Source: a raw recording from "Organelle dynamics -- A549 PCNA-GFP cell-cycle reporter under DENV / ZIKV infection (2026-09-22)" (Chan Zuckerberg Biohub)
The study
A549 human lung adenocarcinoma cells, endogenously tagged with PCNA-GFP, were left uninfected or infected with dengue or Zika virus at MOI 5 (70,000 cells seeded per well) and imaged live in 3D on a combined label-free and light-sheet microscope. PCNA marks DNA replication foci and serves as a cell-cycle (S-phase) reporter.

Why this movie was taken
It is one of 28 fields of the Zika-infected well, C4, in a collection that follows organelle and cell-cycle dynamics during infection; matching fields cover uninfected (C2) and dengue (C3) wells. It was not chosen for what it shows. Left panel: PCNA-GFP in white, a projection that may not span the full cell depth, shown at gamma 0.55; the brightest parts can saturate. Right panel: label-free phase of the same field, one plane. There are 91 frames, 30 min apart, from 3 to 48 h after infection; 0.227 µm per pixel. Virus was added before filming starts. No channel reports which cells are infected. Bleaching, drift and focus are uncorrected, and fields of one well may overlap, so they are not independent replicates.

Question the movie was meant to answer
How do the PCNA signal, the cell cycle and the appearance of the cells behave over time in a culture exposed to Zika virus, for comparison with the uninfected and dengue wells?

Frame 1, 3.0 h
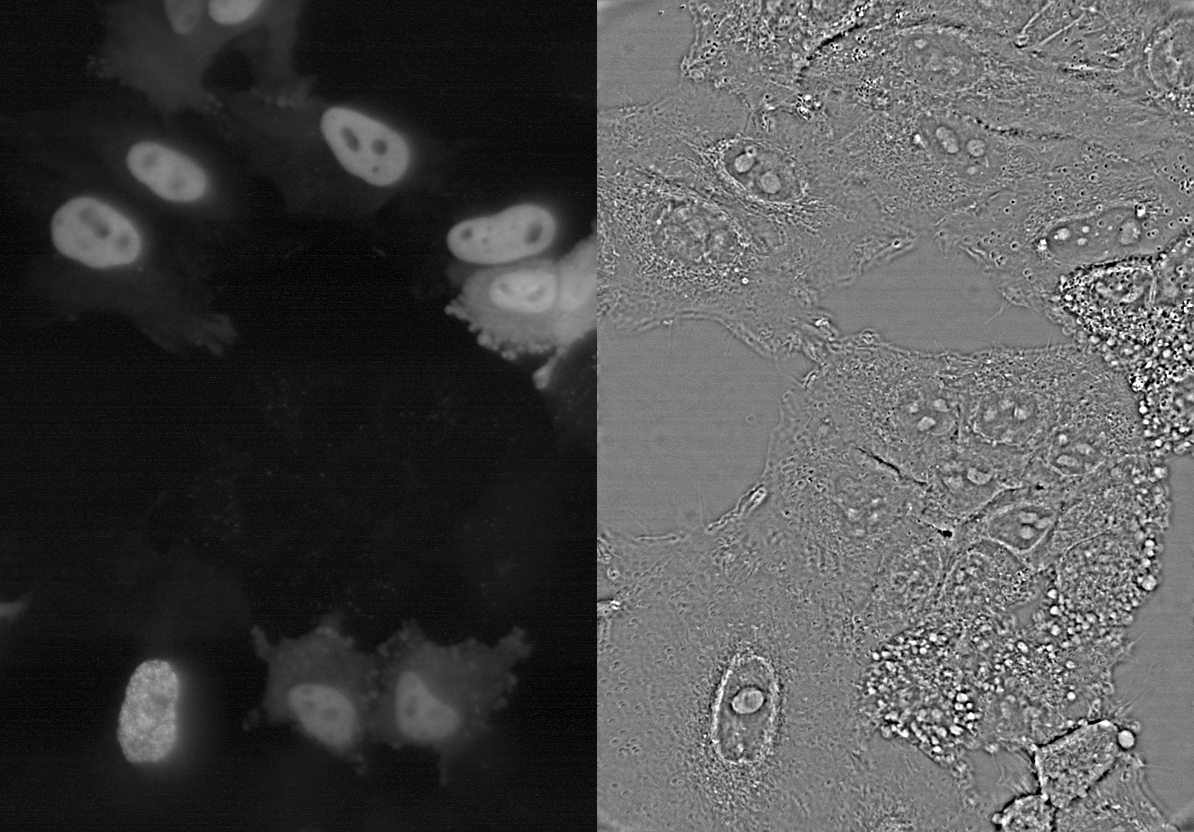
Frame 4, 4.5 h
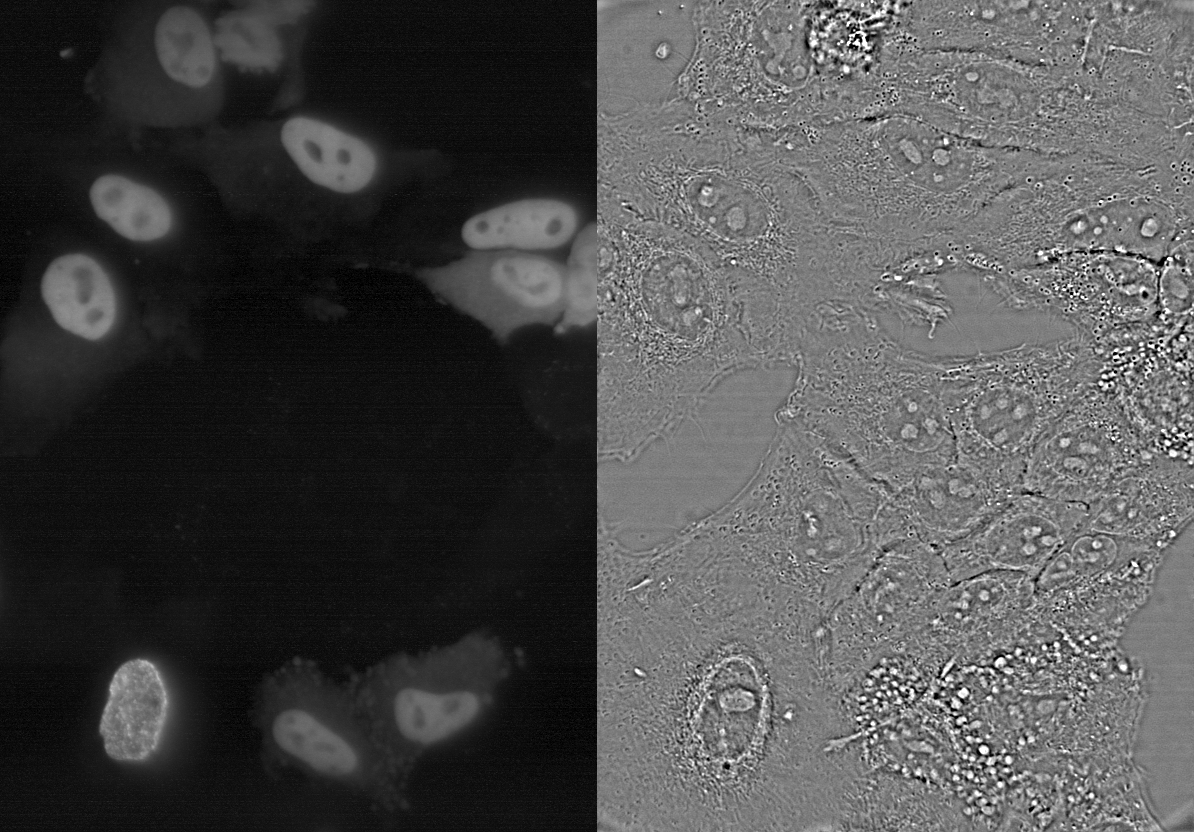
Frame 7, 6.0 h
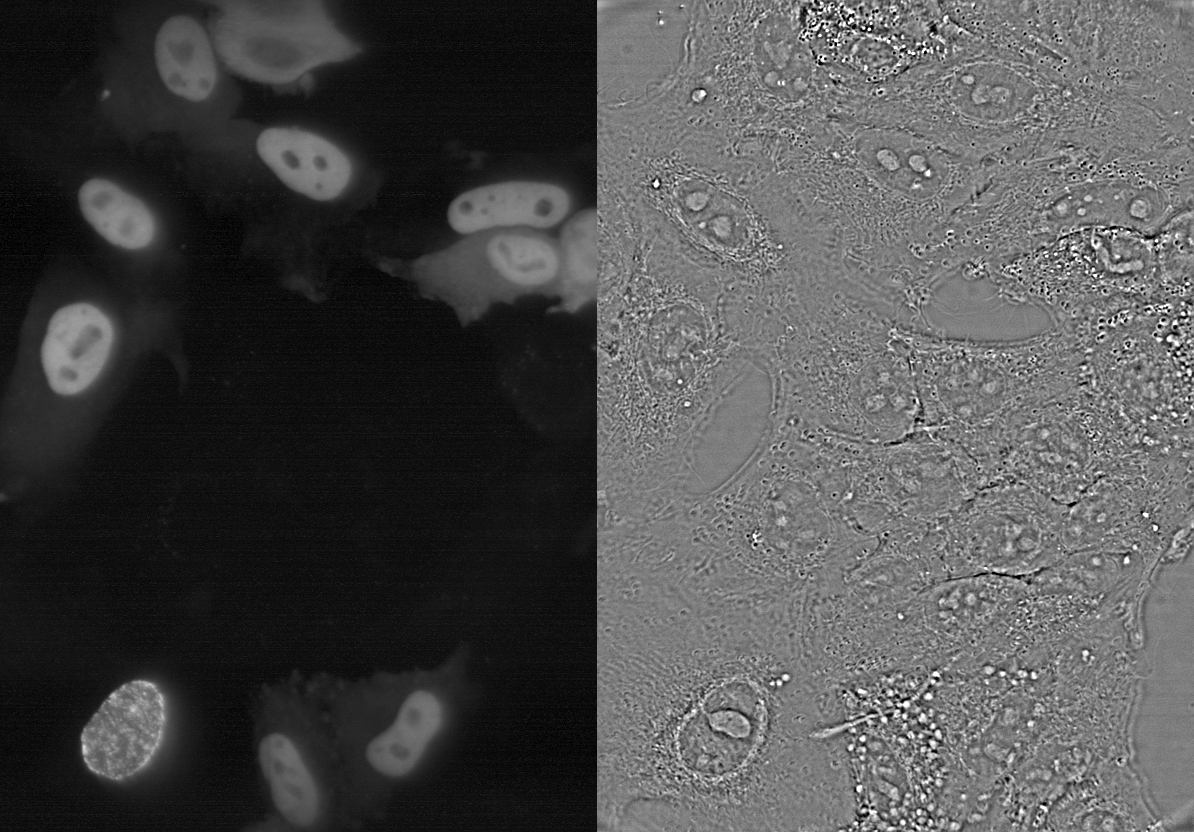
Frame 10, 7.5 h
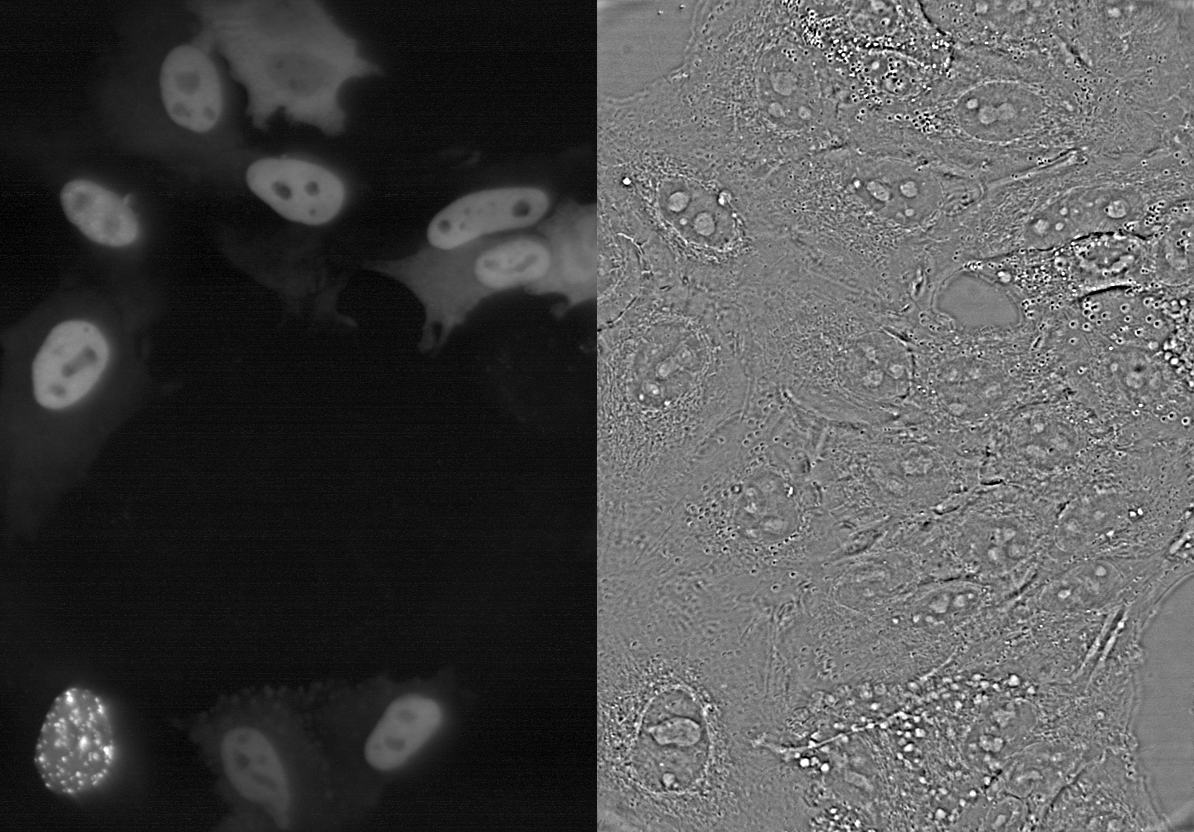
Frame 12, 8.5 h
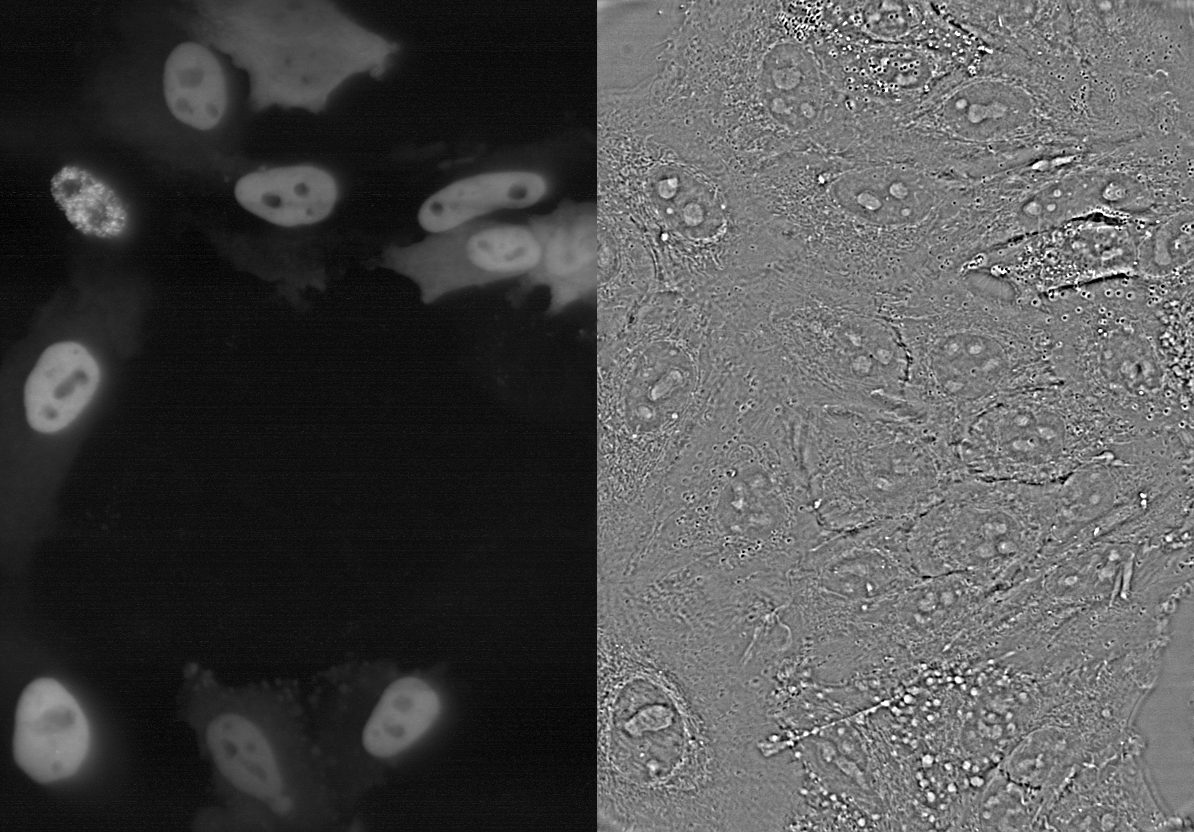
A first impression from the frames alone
A nucleus without foci for about 39 h enters S phase late, while neighbours are dying. Seen: the contact sheets let this nucleus be followed from 3 h to 42 h with smooth PCNA and clear nucleoli, with no foci or rounding in the frames shown. By 42.5 h it fills with foci, which persist to 48 h. S phase lasted about 12-14 h in other cells here, so a whole S phase could not fall between frames. Inference: the cell was either in a very long G1/G0 that ended as nearby cells died and freed space (compensatory proliferation), or it began in G2 and is now re-replicating without mitosis. A virus-driven push into S phase is a third option. The notes report the S entry but not the 39 h pause before it.

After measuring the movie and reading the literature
Newborn cell waits 39 hours before copying DNA
One lung cancer cell in a Zika-exposed dish, probably born just before filming, showed no DNA copying for about 39 hours and then began; two newborn cells in uninfected dishes also rested at least as long, but neither was seen to start, so the rest looks ordinary while the very late start is a single case of unknown cause.

The first reader's observation holds for one nucleus, followed in 91 of 91 frames by two trackers and by eye. PCNA is smooth from 3 to 41.5 h. Fine foci appear at frame 79 (42.0 h) and strong foci from frame 80 to the end. The foci index stays near 0.15, then jumps to 0.64. The same index finds an S phase of about 15 h in an uninfected cell, so none was missed. The projection may not span the cell and merges it with a neighbour in some frames, but it shows foci in other nuclei at the same times; it could hardly hide foci for 78 frames or create them at the end.

The cell starts as one of a mirror-like pair with small nuclei, beaded edges and PCNA still in the cytoplasm, which clears over about six hours. That is how newborn sisters look in uninfected wells. It was therefore probably in G1 or G0, not G2. The birth is inferred, and nuclear size does not settle the matter: 230-240 µm2 at S entry overlaps a control nucleus after S phase (226-250 µm2). A DNA measurement cannot be made here.

Is the rest special to Zika? Long rest is not. Of 15 uninfected newborns followed, two were watched for 39 h or more, and both stayed without foci throughout, for 42 and 45 h. One control pair split its fate: one sister entered S at 21 h, the other never. What speaks against calling the target fully ordinary is that neither long-resting control entered S. Six of 15 uninfected newborns did enter, the latest at least 18 h after birth. In Zika, 4 of 7 entered, the target latest; two died first. These numbers are too small, and the cells too related, to compare rates.

Is it released by dying neighbours? Corpses accumulate from about 33 h. Yet phase images show a closed sheet around the cell, with the nearest clear corpses about 60 µm away or more and no gap opening beside it, though small debris passes closer. Diffusible signals are untested, and nothing shows whether this cell is infected.

The dataset record reports no result. Tagged-PCNA A549 cells are known to enter a spontaneous, p21-dependent, G0-like pause of variable length (PMC11876327). What remains new is one late S entry in an exposed well. It is best read as a long example of the known pause; its cause is untested. The archive's lineage tracks over all 28 fields per well could test for an effect of virus.

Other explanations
1. G2 start with re-replication (about 6 %). For: no mitosis before the S phase; area of 230-240 µm2 overlaps a control G2 nucleus. Against: paired small nuclei with cytoplasmic PCNA that then clear and grow are a post-mitotic pattern. A DNA measurement is missing.
2. Release by neighbour death or space (about 10 % as a contributing trigger). For: corpses accumulate after about 33 h, entry is at 42 h, and small debris passes nearer at frames 61-71. Against: the cell sits in a closed sheet from frame 60 to 85, no gap opens beside it, and the nearest clear corpses are roughly 60 and 95 µm away (estimated by eye). C2_0137 shows an S entry at 21 h after a rest of at least 18 h with no corpses seen in its PCNA panels (phase not inspected), but that rest is much shorter. Diffusible signals untested.
3. Virus-driven arrest or push into S (about 5-10 % as a contributor). For: exposed well; the only 39 h entry is here. Against: 2 uninfected newborns rest as long. Infection of this cell is untested.
4. Identity swap, missed S phase or mitosis (under 2 %). Against: 91-frame strip and two trackers.
5. Projection, focus, gamma or bleaching hiding foci (under 2 %). Against: foci in other nuclei of the same frames are visible, and the index finds control S phases.

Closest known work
Nearest: PMC11876327 (opened), A549 and other TP53 wild-type lung cancer lines with endogenous mRuby-PCNA, uninfected. About 21 % of A549 cells leave mitosis with low CDK2 activity; p21-dependent quiescence prolongs G1, stays vary in length, and the related line NCI-H1944 is described re-entering the cycle. Its caption says Fig. 4d plots single-cell A549 phase lengths; not viewed. Same: cell line, marker type, prolonged G0/G1-like state. Differs: no virus, different tag; no 39 h interval found in the passages read. Left as new: one case of S entry after at least 39 h in a Zika-exposed well.
PMC5464964 (opened): endogenous PCNA as an all-in-one reporter; PCNA falls on cycle exit and rises at S entry. Same: the reporter logic, and the sister's falling PCNA. Differs: other cell types, no infection.
PMC8703172 (opened): spontaneous G0 of variable duration in PC3 and 3T3 cells, sisters leaving G0 hours apart. Differs: cell type and reporter.
PMC5364389 (abstract only): p21 from inherited DNA damage causes G1 arrest in daughters.
PMC9093132 (abstract only): Zika causes unscheduled mitotic entry in neural progenitors; a different phase and cell type.

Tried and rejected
The first all-movie tracker returned nothing; its faster replacement sometimes swaps identity (for example in C2_0126), so counts use hand-seeded tracks with image strips. The threshold mask merged with a neighbour at about frames 53-76, giving areas of up to 425 µm2; rejected. Lost or swapped tracks not counted: C2_0076 left sister after frame 25, dengue lower nucleus from about frame 45, main bottom-left daughter at frame 35. The two dengue nuclei that entered S early were not counted, because their birth was not clear. Birth times in the newborn count come from sheets at 3 h spacing and are approximate; two of the 15 uninfected newborns are daughters of other counted cells, so cells are not independent. The C2_0076 right sister was checked closely over frames 7-30 and at wider spacing to 91. The index rise in the main upper nucleus (0.24 to 0.3) is not foci by eye and coincides with thinning and debris.

